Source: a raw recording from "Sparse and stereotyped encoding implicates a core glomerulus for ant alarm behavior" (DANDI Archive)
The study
The authors image the antennal lobe, the brain's first smell centre, in living clonal raider ants (Ooceraea biroi) given alarm pheromones, general odorants or paraffin oil (negative control). They ask how alarm pheromones are represented across glomeruli and how alike this is between individuals.

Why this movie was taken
It is one of many odour trials, not chosen for what it shows and possibly uneventful. A transgenic worker, 92-99 days into adulthood, expresses the calcium indicator GCaMP6s in olfactory sensory neurons, whose axons end in the glomeruli; signal brightens as calcium rises. The alarm pheromone 4-methyl-3-heptanone (12%) is given from 2.3 to 7.3 s. Right antennal lobe; up is lateral, right is anterior, though the picture may be rotated or mirrored. Left: fluorescence, dim planes brightened. Right: largest dF/F among planes against the first two volumes, black 0% or less, white +150%; falls are not shown. Two-photon, 40 volumes, about 1.2 s apart, 0-47.18 s. Maximum projection of 8 of 33 planes (35-140 µm deep), so depth is lost. Pixels 0.385 µm. Sideways shifts were corrected plane by plane; depth drift and bleaching were not. Movement or drift can cause speckle, patches or bright edges at right.

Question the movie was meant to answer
Does the calcium signal change around the odour, where and when, and can any change be told apart from movement or drift?

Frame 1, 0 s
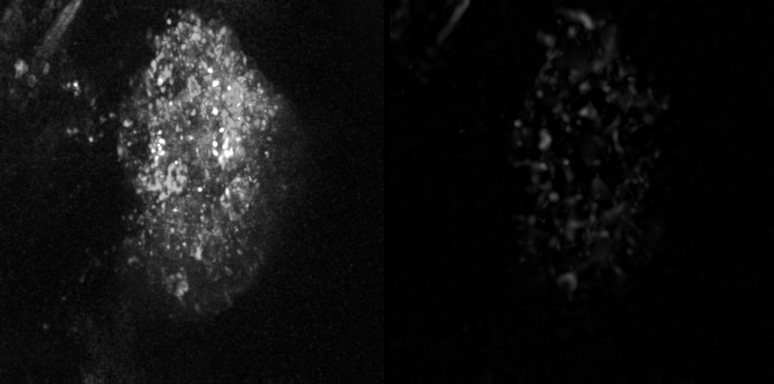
The antennal lobe is at rest, about 2 s before the alarm pheromone arrives. Olfactory sensory neurons in the antenna send their axons here, and in insects those sharing a receptor generally converge on one glomerulus, where they synapse with projection neurons and local interneurons. The clonal raider ant has roughly 500 glomeruli (PMC11265976), so many are crowded and overlaid in this projection. When an odorant opens receptor channels, spikes reach the axon terminals and calcium enters through voltage-gated channels; GCaMP6s, carried only by the sensory neurons, reports that presynaptic input. The trial asks which glomeruli 4-methyl-3-heptanone recruits.

Sensory terminals fill an oval neuropil with a granular texture, and some clusters form lobed or ring-like outlines, probably individual glomeruli with axons packed toward their rims. Their resting brightness reflects indicator level, axon density and basal calcium, so bright does not mean active. The most intense puncta could be swollen terminals or, in an ant this old, autofluorescent granules.

The change map holds only faint scattered flecks. Because this volume is half of its own baseline, and even the elongated structure outside the lobe, perhaps a trachea, shows a streak, they probably reflect tissue movement and noise. A real response should fill a whole glomerulus and follow the odour.

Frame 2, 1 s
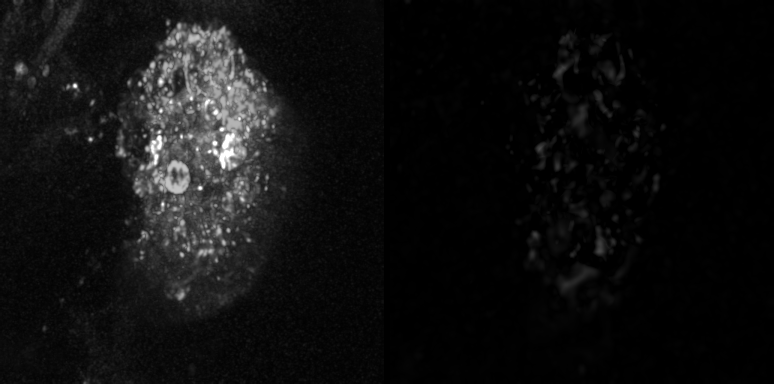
The alarm pheromone is still about a second away, so nothing here can be an odour response. What changed is most likely which depth of the lobe is being sampled. The brain probably shifted along the depth axis, as a living ant's brain can when haemolymph pumping or muscles move it.

Beside the brightest terminals on one flank, a patchy loop gives way to a crisp, rounded glomerulus whose sensory axons pack a thick rim around two dark, axon-poor cores. The cores probably hold projection-neuron and interneuron processes, which lack the indicator. This glomerulus barely registers in the change map, which gives no sign of a calcium rise, although the test is weak because this volume is itself half of the baseline. Thin fibres appear near the lobe's tapered end while the elongated structure outside fades, and flecks remain scattered, all fitting a new optical level.

This shift also blends two depths into the baseline, so later changes need to be sustained and glomerulus-shaped to count.

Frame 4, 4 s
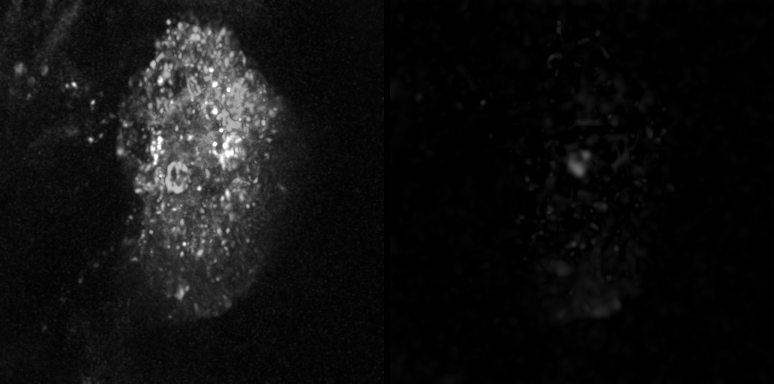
Sensory axons of one glomerulus may have begun responding to the alarm pheromone, but this is not yet secure. A compact, two-lobed rise about 6 µm across appears in mid-lobe, between the two brightest terminal clusters and overlapping the edge of the rimmed glomerulus. It shows in the volume closest to odour onset (about 2.4 s) and grows from about 29% to 34% by 4 s. If real, 4-methyl-3-heptanone is opening receptor channels in one sensory neuron class, and the resulting spikes bring calcium into its converging terminals. The two lobes may be parts of one glomerulus or two neighbours.

The rimmed glomerulus keeps its closed, two-cored outline from 2 to 4 s, so depth changed little while the spot held its place and shape, which favours calcium. Against that, the two earlier volumes are the baseline, so this is the first volume in which any drift could show in full, and the fluorescence beneath the spot had brightened mostly with the depth shift before the odour. The onset is also early: in similar recordings from this species, responses were typically not detected in the first five volumes (PMC11265976).

The broad, faint haze at the lobe's dim, rounded end has no glomerular shape and is probably drift. Most of the lobe shows no clear response.

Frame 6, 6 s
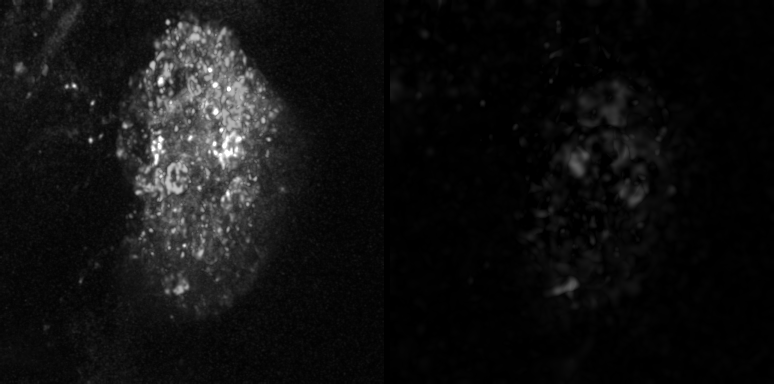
Sensory terminals in a second place are probably beginning to respond while the alarm pheromone is still flowing. Across the lobe from the first spot, an elongated smear at 5 s becomes a patchy curve at 6 s, over a glomerulus that was flat at 4 s and now averages about 15% above baseline, as a textured terminal cluster becomes clearer there. It is still incomplete, so focus could contribute.

The first spot stays in place through 5 s and is only a little weaker at 6 s. If it is calcium, sensory neurons are still firing and entry roughly balances clearance; the slight fading could be receptor adaptation, presynaptic inhibition or focus.

A soft patch nearer the tapered end strengthens over both volumes, but parts of its border are straight, which no glomerulus would be, so motion or its correction probably shapes it.

Depth has shifted only modestly: the rimmed glomerulus opens on one side at 6 s but remains recognisable. The haze at the dim end gives way to a sharp streak where a bright terminal cluster changes shape, and both are probably drift.

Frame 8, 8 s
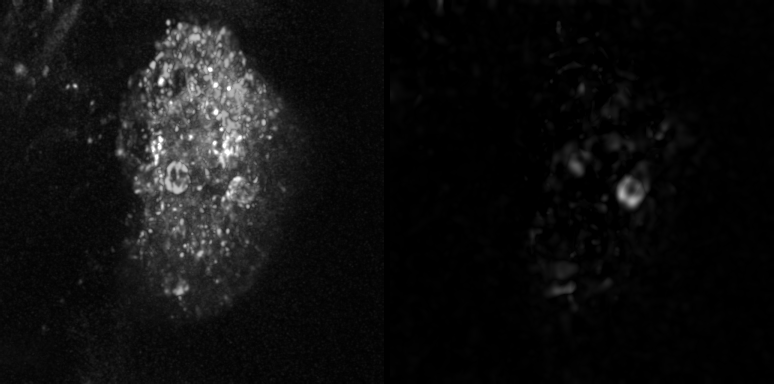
Sensory axons of a second glomerulus now carry the strongest calcium rise so far. Across the lobe from the first spot, the patchy curve at 6 and 7 s becomes a complete bright ring at 8 s, matching a rounded, textured glomerulus about 8 µm across in the fluorescence. Its mean rise almost triples, from about 15% to 43%. The dim centre fits terminals packed toward the rim around an axon-poor core.

The jump comes just after the odour should have stopped but is unlikely to be an off response, because the rise had already begun during the odour; accumulating odour, firing and calcium, with a slow indicator, could carry it past the end. Depth explains little of it: the rimmed glomerulus only tightens its outline slightly in this volume, and at its closely similar form between 2 and 5 s the ring was absent or barely begun.

The first spot has dimmed steadily since 5 s, perhaps as drive ends or adapts, though focus could contribute. The tapered-end patch largely fades, weakening it as a responder. The dim-end streak remains suspect.

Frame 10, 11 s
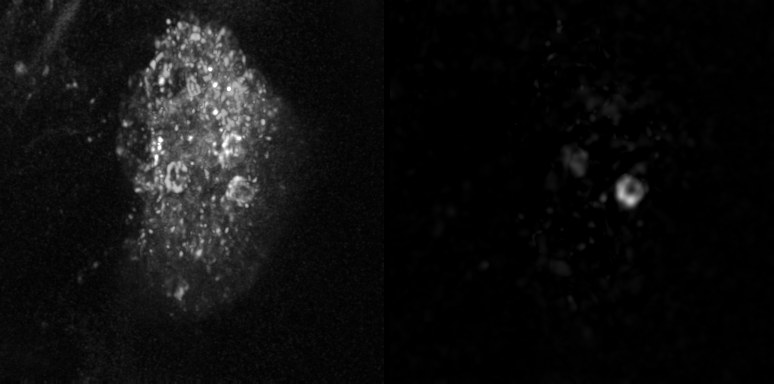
Sensory terminals in the second glomerulus reach their calcium peak about 2.4 s after the alarm pheromone should have stopped. The ring strengthens from 8 s to about 10 s, when its mean rise is near 55%, and has dimmed only slightly by 11 s. It stays on its textured glomerulus, and the rimmed neighbour, back to its slightly open form of 6 and 7 s when the ring was only a weak patch, barely registers. The rise has therefore grown several-fold at a similar depth, which makes real calcium far likelier than drift. Odour lingering on the antenna, continued firing, or slow calcium clearance and GCaMP6s unbinding could all carry the peak past the odour; this movie cannot separate them.

The first spot is declining: its compact core has dimmed to a softer, low patch by 11 s. Sensory drive there may have ended or adapted, but the whole lobe is dimming too, by about 8% since 6 s, so bleaching or focus could produce much of this fall.

The dim-end streak vanishes by 10 s, supporting drift. The soft haze toward the tapered end remains weak and unresolved, and most glomeruli still show no clear rise.

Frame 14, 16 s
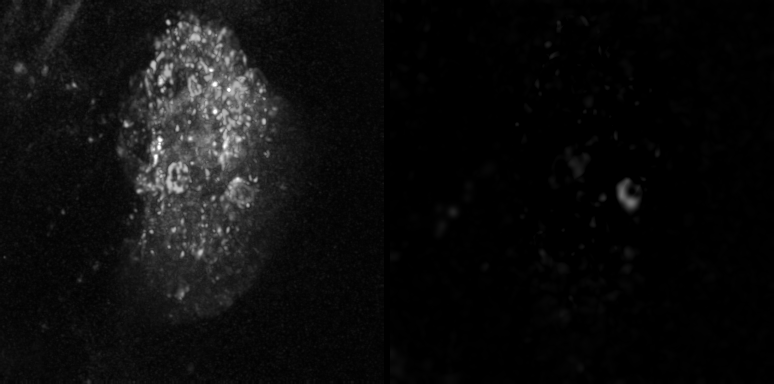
Sensory terminals in the second glomerulus are slowly coming down from their calcium peak, nearly 9 s after the alarm pheromone should have stopped. The ring falls to about half its strength between 11 and 16 s and becomes a crescent as one side fades further, while its textured glomerulus stays recognisable. In other neurons GCaMP6s usually decays within a few seconds of firing, so slow unbinding alone is a weaker explanation; lingering odour, continued spiking or slow calcium extrusion probably contributes. The uneven fade could reflect axons recovering at different rates, but a small depth shift is equally plausible, because the bright terminal cluster nearby also changes form.

The first spot is close to baseline. Its weak patch wavers, blurring at 13 s, sharpening at 15 s and fading at 16 s, so the rebound is probably focus rather than renewed activity. The tapered-end haze is largely gone, without having formed a glomerulus-shaped response. The rimmed neighbour stays recognisable, open on one side, and still barely registers.

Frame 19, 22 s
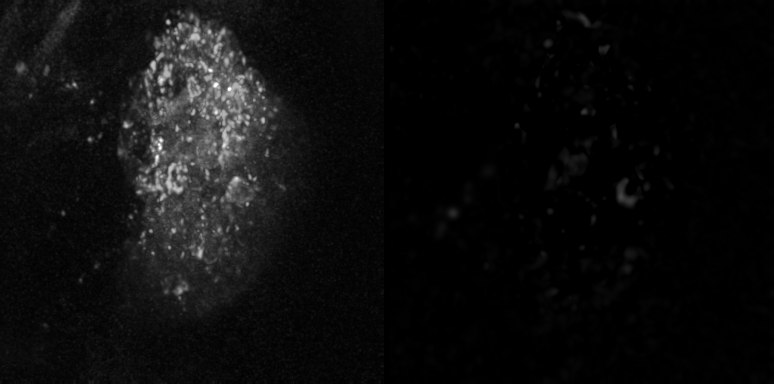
Sensory terminals in the second glomerulus are still recovering slowly, almost 15 s after the alarm pheromone should have stopped. Its rise fades between 16 and 22 s but stays a crescent in every volume, and its textured axon mass keeps its place. Slow calcium clearance or lingering receptor drive could explain this. However, part of such a long tail may now be a fixed error from comparing this depth with the mixed-depth baseline, which could also account for the crescent shape.

Depth is creeping again by the end of this interval: the rimmed neighbour, steady until about 20 s, is clumpier and more broken by 22 s.

The region of the first spot keeps a weak, wavering patch, broadest and strongest around 21 s. It is now more elongated than the compact early rise and has no new stimulus to follow, so shifting focus is likelier than renewed firing.

A thin edge at the tapered end and scattered flecks at 22 s look like movement. No additional glomerulus is convincingly recruited.

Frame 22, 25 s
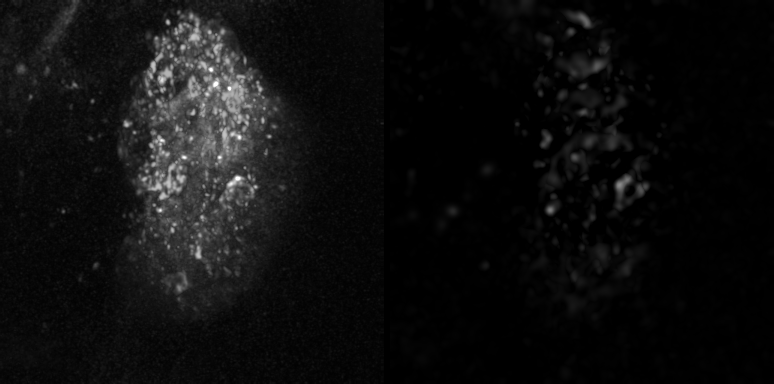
The brain is probably moving to another depth, and this now masks whatever odour signal remains in the sensory terminals. Flecks, arcs and soft patches spread across most of the lobe from 23 s and become much stronger at 25 s, about 18 s after the alarm pheromone should have stopped. The terminals change form too: the rimmed glomerulus breaks further into a patchy loop, and the second glomerulus turns from a filled, textured mass into a bright arc around a darker core. A lobe-wide burst of sensory firing is a poorer explanation, since it should fill glomeruli rather than trace fragments and edges, though a small diffuse calcium rise cannot be excluded. A smooth arc that is clear by 25 s sweeps across several glomeruli, whereas one receptor class should fill its own, so it is more likely a tissue boundary displaced in depth.

The second glomerulus's crescent nearly closes at 23 s, shrinks at 24 s and returns as a brighter, broken ring at 25 s. Shifting focus fits that wavering better than renewed receptor drive, so its brightness no longer measures calcium recovery. The patches around the first spot are equally unreliable.

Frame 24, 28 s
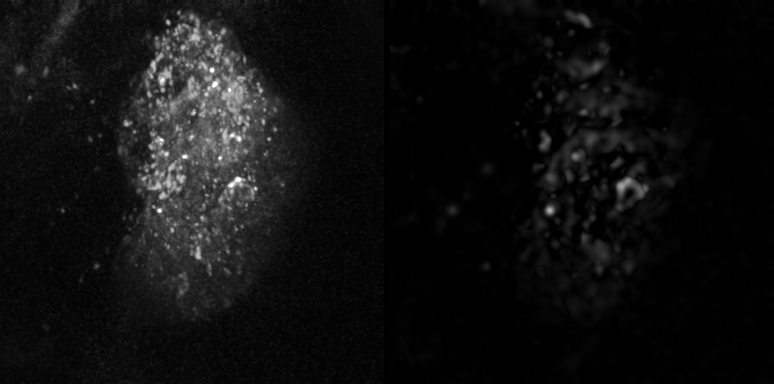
The brain appears to have largely settled at its new depth rather than moving back, so the sensory terminals are still being compared with a baseline from other levels. Many of the same flecks and arcs hold their places from 25 to 28 s, and the rimmed glomerulus does not regain its crisp outline. This persistence reflects a fixed mismatch and is not evidence of sustained firing.

The second glomerulus's broken ring closes at 27 s and changes little by 28 s, around the same bright arc of axons. Residual calcium may contribute, but the ring can no longer be read as recovery.

A faint haze broadens at 28 s, reaching the lobe's dim, axon-poor margin. About 21 s after the odour should have stopped, further drift is likelier than new receptor drive, though a weak, diffuse calcium rise remains possible. One flank punctum also brightens, but it is far smaller than a glomerulus and is probably a terminal or granule coming into focus.

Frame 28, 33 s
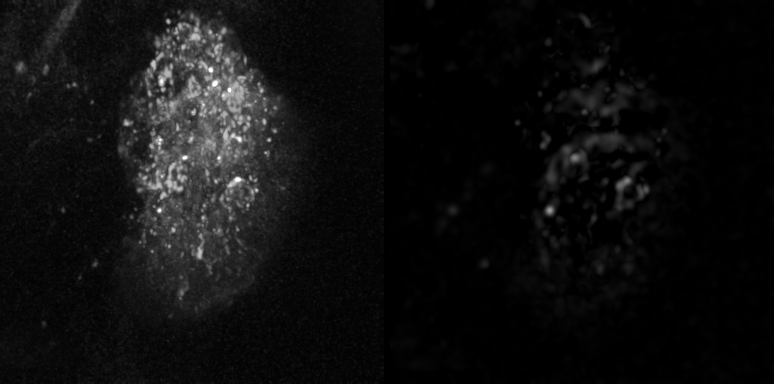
The mismatch between the sensory terminals and their baseline is easing, probably because the brain is creeping a little in depth again. Flecks and patches above a modest threshold shrink from about 14% of the lobe at 28-30 s to 8% at 33 s. The return is partial: the rimmed glomerulus remains a patchy loop, much as it was at the start, and the elongated structure outside the lobe has not regained its first brightness. The haze across the lobe's dim margin retreats after 29 s, which favours drift over a diffuse calcium rise.

The second glomerulus's ring thins and breaks from 31 s, with its bright arc of axons still in place. Waning calcium could add to this dimming, but changing focus is enough to explain it.

The smooth arc across several glomeruli keeps its strength and stands out more as the haze around it retreats, as expected of a displaced tissue boundary rather than a fading response. The flank punctum peaks near 29 s and fades, and no new glomerulus is convincingly recruited.

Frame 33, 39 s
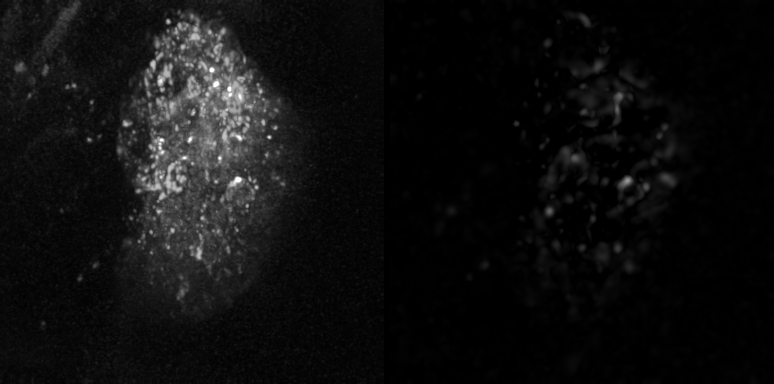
The brain is probably rocking back and forth in depth. The rimmed glomerulus regains a clearer ring-like outline at 36 s and is patchy again by 39 s. Several fine flecks near the tapered half weaken at 35 s, nearly vanish at 36 s and return in the same places by 38 s, while the terminals underneath largely keep their layout.

The second glomerulus wavers too: its ring weakens to 35 s, closes brightly at 36 s and breaks again by 39 s, about 32 s after the odour should have stopped. Calcium left from the odour should decline, not rebound, and no new stimulus is listed, so shifting focus around its bright axon arc explains the wavering best, though spontaneous firing cannot be excluded. At 36 s the rimmed neighbour looks much as it did from 12 to 21 s and the ring is nearly as strong as its crescent was at 17-21 s, so either residual calcium or a fixed baseline mismatch may persist at that depth.

The smooth arc across several glomeruli holds through 36 s, then weakens and fragments, supporting a displaced tissue boundary. A soft patch beyond the second glomerulus, toward the dim margin, strengthens at 39 s; it is too brief and poorly shaped to count as recruitment.

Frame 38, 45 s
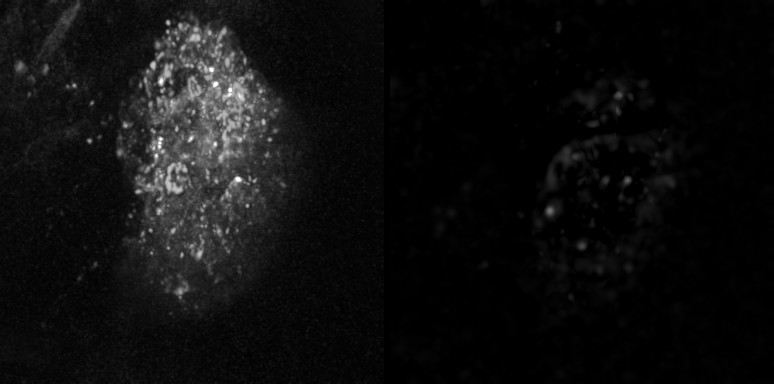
The brain keeps rocking in depth, and brief returns toward an earlier level give a better look at the second glomerulus. The rimmed neighbour regains a crisper outline at 40 and 45 s, and the fleck at the tapered end disappears or nearly disappears in the same volumes, as expected if focus alternates between levels.

At 40 s the second glomerulus shows a compact crescent resembling its response near 20 s, but by 45 s only a few faint points remain. Because the rimmed neighbour looks alike in both volumes, falling presynaptic calcium could contribute. However, the ring returns at 41 and 42 s, and the glomerulus's textured axon mass also becomes less distinct by 45 s, so focus may explain the loss. With the odour off for almost 38 s, the movie cannot date full recovery.

The smooth arc strengthens again at 41 s and then weakens; its sweep across glomeruli still suggests displaced tissue. The flank punctum brightens again but remains smaller than a glomerulus, and the soft patch beyond the second glomerulus does not consolidate. No new recruitment is convincing.

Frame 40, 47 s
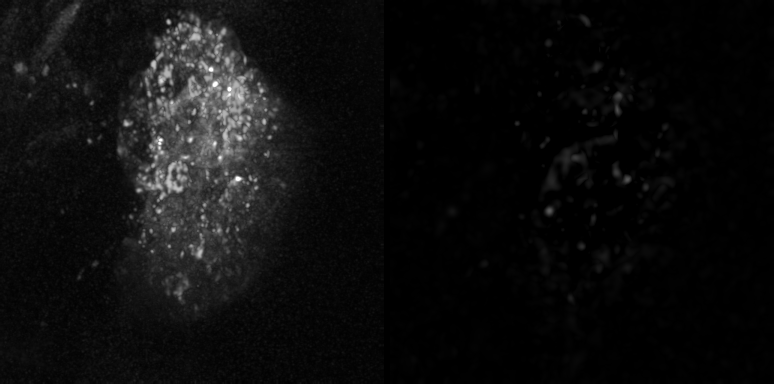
Sensory terminals in the second glomerulus have probably lost most of their odour-driven calcium by the end of the trial, about 40 s after the alarm pheromone should have stopped. At 46 s the rimmed neighbour is again fairly crisp, close to its form while the ring and crescent were prominent from 8 to 22 s, yet little more than one punctum remains. Bleaching or an imperfect depth match could also lower it.

By 47 s the rimmed glomerulus is a patchy loop again and a small hook reappears at the second glomerulus, so the brain has probably shifted once more; renewed firing would not explain both. The smooth arc now ends at an abrupt straight edge, which is unlike any axon bundle and favours motion or its correction.

Overall, the second glomerulus's sustained ring remains the one credible response. The first spot rose near the odour and faded, but it lay on the edge of the depth-sensitive rimmed glomerulus and stays only a candidate. One trial cannot show reliability, and drift may hide weaker responses.

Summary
Olfactory sensory neurons carry odour signals from the antenna to the antennal lobe. GCaMP6s reports calcium in their terminals, where calcium entry drives transmitter release onto projection neurons and local interneurons. At rest (0-1 s), the lobe showed only scattered flecks as the brain shifted in depth. Around odour onset (about 2.4 s), a compact mid-lobe spot appeared on the edge of a rimmed glomerulus, grew to about 36% at 5 s and had faded to a weak patch by 11 s; it may be one glomerulus responding, but drift is not excluded. Across the lobe, a second glomerulus began to brighten at 5-6 s, during the odour, formed a bright ring at 8 s, peaked near 10 s at about 55%, and declined to a crescent by 16-22 s, with a half-time near 6 s. Lingering odour, continued spiking or slow calcium clearance could explain this tail. From 23 s, depth movement spread arcs and flecks through the lobe, and the second ring repeatedly faded and returned. By 46 s little of it remained, even near its earlier depth. Most glomeruli never showed a convincing rise, in keeping with the sparse responses to this pheromone reported in this species (PMC11265976).

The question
The movie answers partly. Calcium very probably rises in one glomerulus, the second. Its ring fills a glomerulus, starts during the odour, and more than triples between 7 and 10 s while the rimmed neighbour keeps a similar form and barely registers. A second trial of the same odour in this ant shows the matching glomerulus brightening from about 6-7 s and peaking near 10 s; its paraffin oil trial shows no such ring, although that trial samples a different depth. The first spot is only a candidate. It kept its place at steady depth and faded, but it appeared in the first volume outside the baseline, overlaps a depth-sensitive rim, and is earlier than responses usually are in similar recordings (PMC11265976). In the second trial, a patch over that same rimmed glomerulus switched on and off with depth. Drift best explains the dim-end streak (6-8 s), the smooth arc (from 25 s, abruptly cut at 47 s) and most changes from 23 s onward. Full recovery cannot be timed and weak responses may be hidden.

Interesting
1. The second glomerulus peaks about 2.4 s after the odour should have stopped and decays slowly. Odour held in the antennal sensilla, continued firing or slow calcium extrusion could do this. Confidence is moderate for the late peak, since it recurs in the second trial, and low for the cause. An odour-delivery sensor with recordings of receptor neuron spiking would test it.

2. The second glomerulus responds as a ring around a dimmer centre. Sensory terminals may occupy the rim, with projection-neuron and interneuron processes in the core. Confidence is moderate for layering in general but low for this ring, which changes with focus. Unprojected stacks with synaptic and projection-neuron labels would test it.

3. Bright terminal clusters flanking mid-lobe lose roughly a quarter to two fifths of their brightness between 6 and 22 s, while the rimmed glomerulus loses about a tenth. Lateral inhibition could lower basal calcium, and the change map would not show such a fall. Depth drift or bleaching is likelier, particularly as one cluster partly recovers when depth rocks back near 40 s, so confidence is low. Signed changes in motion-corrected volumes, paraffin trials and GABA-receptor blockers would separate these.

